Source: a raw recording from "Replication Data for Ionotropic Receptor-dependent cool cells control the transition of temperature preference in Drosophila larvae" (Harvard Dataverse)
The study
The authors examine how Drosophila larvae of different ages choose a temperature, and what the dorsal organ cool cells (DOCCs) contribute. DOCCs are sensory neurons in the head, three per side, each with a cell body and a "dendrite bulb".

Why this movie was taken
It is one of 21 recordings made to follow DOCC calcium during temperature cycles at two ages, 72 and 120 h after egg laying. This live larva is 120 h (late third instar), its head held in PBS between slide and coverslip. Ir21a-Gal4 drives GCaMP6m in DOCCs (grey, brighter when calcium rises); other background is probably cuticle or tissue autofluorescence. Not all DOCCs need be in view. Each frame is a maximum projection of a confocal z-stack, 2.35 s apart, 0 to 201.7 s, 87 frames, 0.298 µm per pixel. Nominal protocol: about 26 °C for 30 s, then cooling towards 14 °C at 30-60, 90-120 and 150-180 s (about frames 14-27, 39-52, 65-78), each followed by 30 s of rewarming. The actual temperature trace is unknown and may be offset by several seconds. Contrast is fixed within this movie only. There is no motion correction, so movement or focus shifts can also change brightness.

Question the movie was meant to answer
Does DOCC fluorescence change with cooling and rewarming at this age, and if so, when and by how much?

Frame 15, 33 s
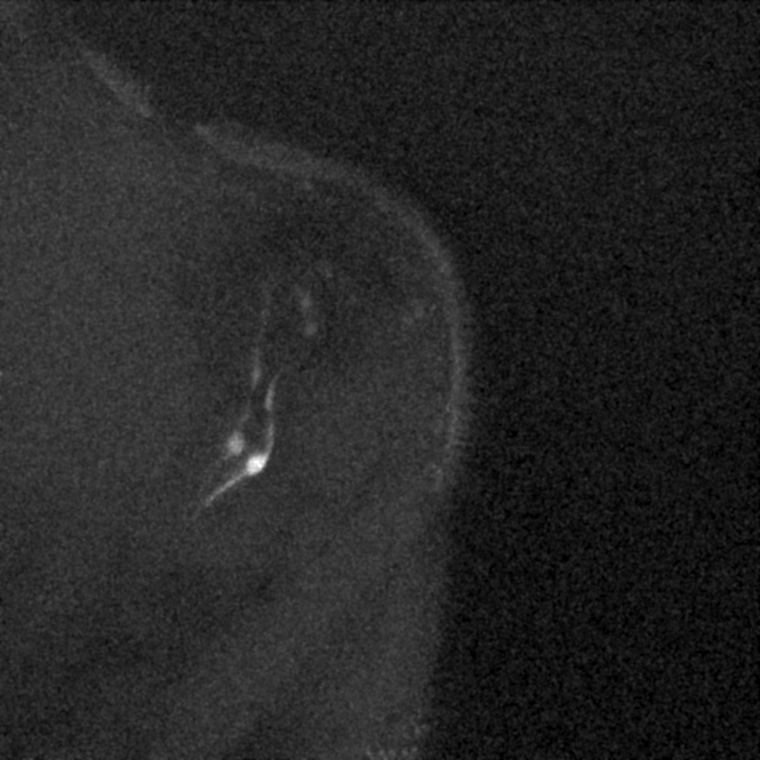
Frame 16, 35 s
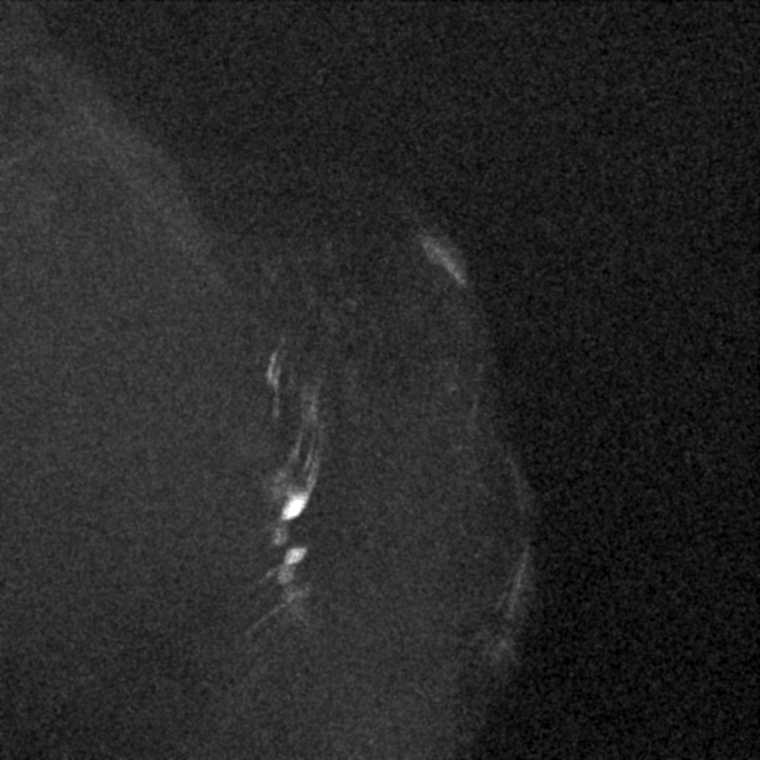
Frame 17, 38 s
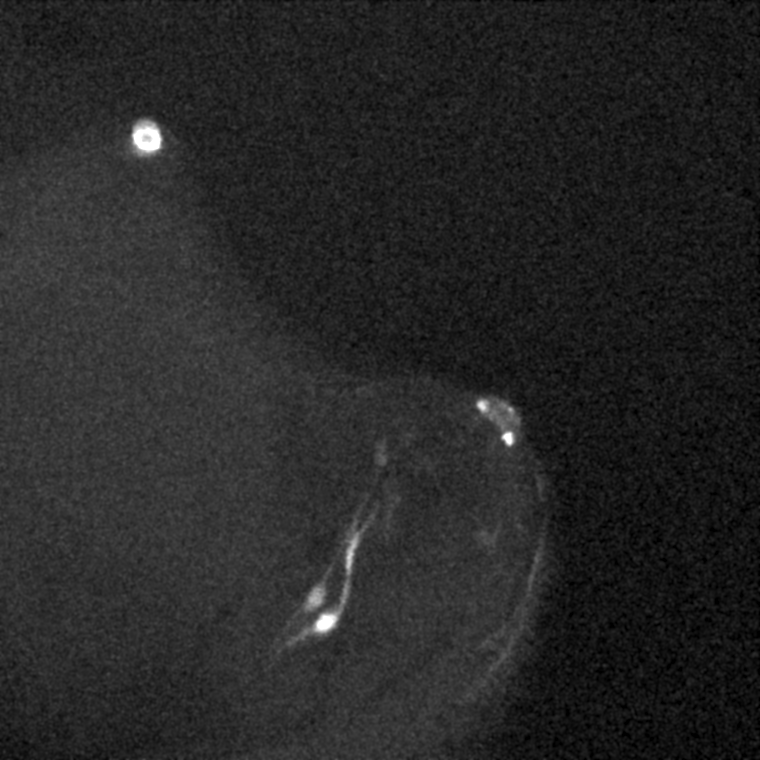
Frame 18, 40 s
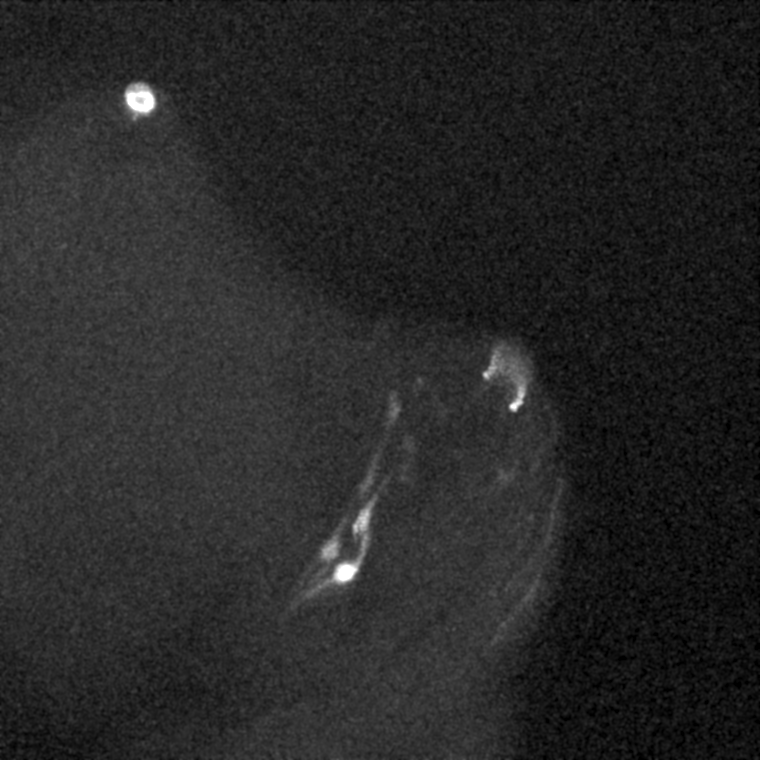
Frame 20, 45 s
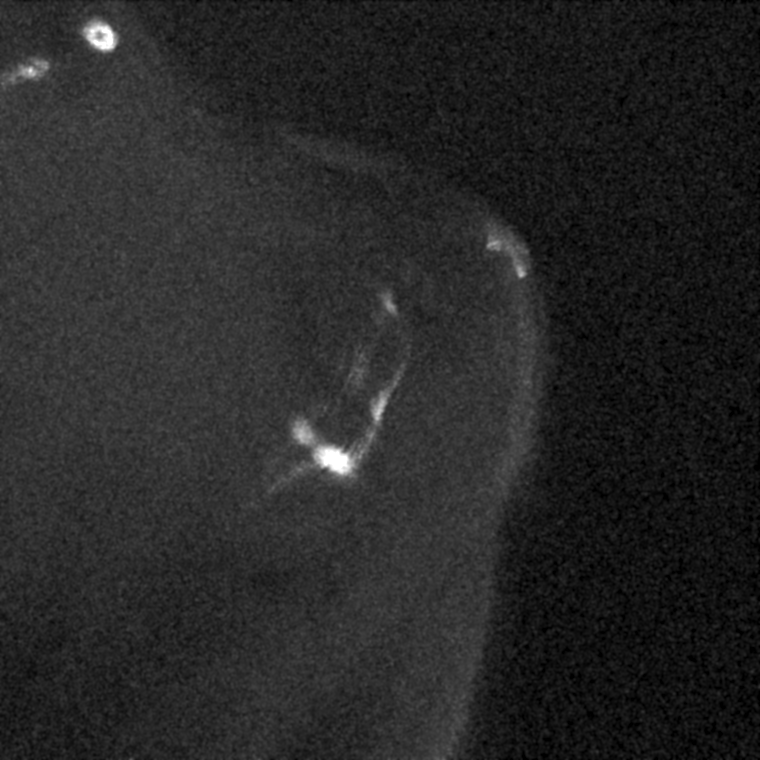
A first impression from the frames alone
The active window narrows from both ends: responses start later each cycle and also end earlier. Seen: the brighter soma rises about 0, 6 and 13 s after nominal cooling onset. The dimmer, unclipped soma halves by about 64 s in cycle 1, loses about two-thirds by 120 s in cycle 2, and has already halved by 178 s in cycle 3, just before nominal rewarming. Inference: a temperature trace that simply lags its schedule would delay both onset and offset, so the explanation favoured in my summary is incomplete. Alternatives are a warmer mean or smaller temperature swing in later cycles, with cells firing only beyond a temperature or rate threshold, or a threshold that shifts with history in the neurons. Focus drift may shorten the apparent window at its end.

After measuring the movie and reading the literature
Cool cells' response window shrinks with each cycle
In six of six recordings, a fly larva's cool-sensing neurons stayed bright for a shorter time in each of three cooling rounds; a cooler that drifts warmer is the likeliest cause, but no temperature record was available to test that.

The test that would settle the cause, these traces against the measured temperature, could not be run. What follows separates what is seen from what is inferred.

Seen. Dorsal organ cool cells brighten on cooling. In the main movie the brighter cell is above half-height for 39, 27 and 18 s in the three cycles; it starts 1, 7 and 14 s after nominal cooling and ends 10, 4 and 2 s after nominal rewarming. Fixed thresholds give the same order. The dimmer cell narrows in soma (26, 19, 11 s) and bulb (21, 18, 10 s). One measurement does not follow: the brighter cell's bulb gives 17, 20, 10 s, but its box missed the bulb while the head moved.

The reader's "ends before rewarming" needs correction. Each frame is a projection of a finite stack, and near 178 s the dim soma and axon leave it while the same cell's bulb remains bright and a cuticle crescent enters. The brighter soma ends after scheduled rewarming in 3 of 3 cycles.

Narrowing occurs in 6 of 6 recordings, including both 72 h ones, so it is not a feature of late larvae. Three of the six have usable traces throughout (main, other4, other5); the others lose the cell in places. Focus alone is unlikely: in other4 soma, dendrite and bulb are visible together and width still falls from 45 to 22 s, although focus also skews soma against bulb there.

A schedule that merely lags is not enough. In four of six recordings background tissue steps at the scheduled switches, 24 of 24 within 5 s, while neuronal onset slides 8-14 s in main, other3, other4 and other5. The blocks were chosen for agreement, and the test failed in the main movie itself.

Inferred. I favour a device drifting warmer (about 60%): Methods describe a Peltier on a heat sink with a 2 A supply and no stated feedback, and onset depending on temperature level is reported for these cells, citing Klein et al.. Against it, onset and offset shift unequally, and troughs do not keep falling in the main movie. A threshold that shifts with history (about 20%) fits equally well in kind.

The source paper, the nearest work opened, compares peaks and probably plots the mean trace in Fig 3C, which I could not view; cycle timing is not discussed in the text I read. Klein et al. could not be opened. The pattern is solid, its cause untested and probably ordinary: cycles should be compared by measured temperature, not nominal time.

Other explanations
1. History-dependent neuronal threshold: about 20%. FOR: in 4 of 6 movies the non-neural steps stay on time while neural onset slides; same direction in 6 of 6. AGAINST: drift predicts the same, and no measurement here separates them. S4 (text and caption) says responses barely decline in constant cold for 60 s, which speaks against strong desensitisation but not against a threshold shift.
2. Focus, projection or bleaching alone: about 15%. Each frame is a maximum projection of a finite stack, so a cell leaving the stack looks like a cell switching off. FOR: focus plainly sweeps with temperature in the main movie and explains the dim soma ending before 178 s; background falls about 15%; dim-soma peaks fall (about 630, 522, 441). AGAINST: soma and bulb both narrow, narrowing survives half-height scaling, and in other4, where soma, dendrite and bulb are visible together at onset and offset, width falls 45 to 22 s. But other4 also shows soma fading before bulb at offset and bulb rising after soma at onset, so focus contributes there too.
3. Schedule period longer than 60 s, or pure lag: under 5%. It would delay offsets equally; offset intervals in main are 53.8 and 58.3 s.
4. Tracking or movement: cannot explain main, other4 and other5; does corrupt other2, other6 cycle 3 and other3 at 33-36 s. Display scaling is fixed within each movie and cannot cause it; clipping hides amplitude but not half-level crossings of the unclipped dim cell. Omitting the last stack is irrelevant.

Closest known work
Nearest opened: PMC8055001 (source; opened, large parts read). Same recordings: DOCCs brighten on cooling and dim on warming; peak compared by age; little decline in constant cold. What is left as new: only the cycle-by-cycle timing, which is not discussed in the text read and may be plotted in Fig 3C.
PMC11459462 (opened, passages): 2 A Peltier, z-stack imaging; states, citing Klein et al. 2015, that A- and B-type DOCCs activate at about 32 and 26 C on falling ramps, i.e. onset depends on temperature level. No cycle-by-cycle narrowing in passages read.
PMC4851551 (opened, passages): DOCC GCaMP6m follows 14-20 C sinusoids; a supplement caption says cell bodies stay in the imaging field throughout there. No timing drift in passages read.
PMC10641456 (opened, passages): cool-cell responses across larval stages; no cycle-history effect in passages read.
PMC4299240 (Klein et al. 2015): attempted, not in the open collection, unread. PMC9701816: search hit only, not opened.

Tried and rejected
First soma track failed in frames 2-10 and 55-65; repaired with hand anchors. Lateral registration as a thermal proxy was dominated by animal movement and failed in other3. The background proxy failed in main (weak correlation 0.61, scattered steps) and in other6 (block follows neuron or movement). Brighter-cell bulb timing discarded: widths 16.6/19.6/10.0 s do not narrow in order, but the fixed box misses the bulb during head movement; it is a measurement that does not support the claim. Bright-soma amplitude not compared because of clipping.

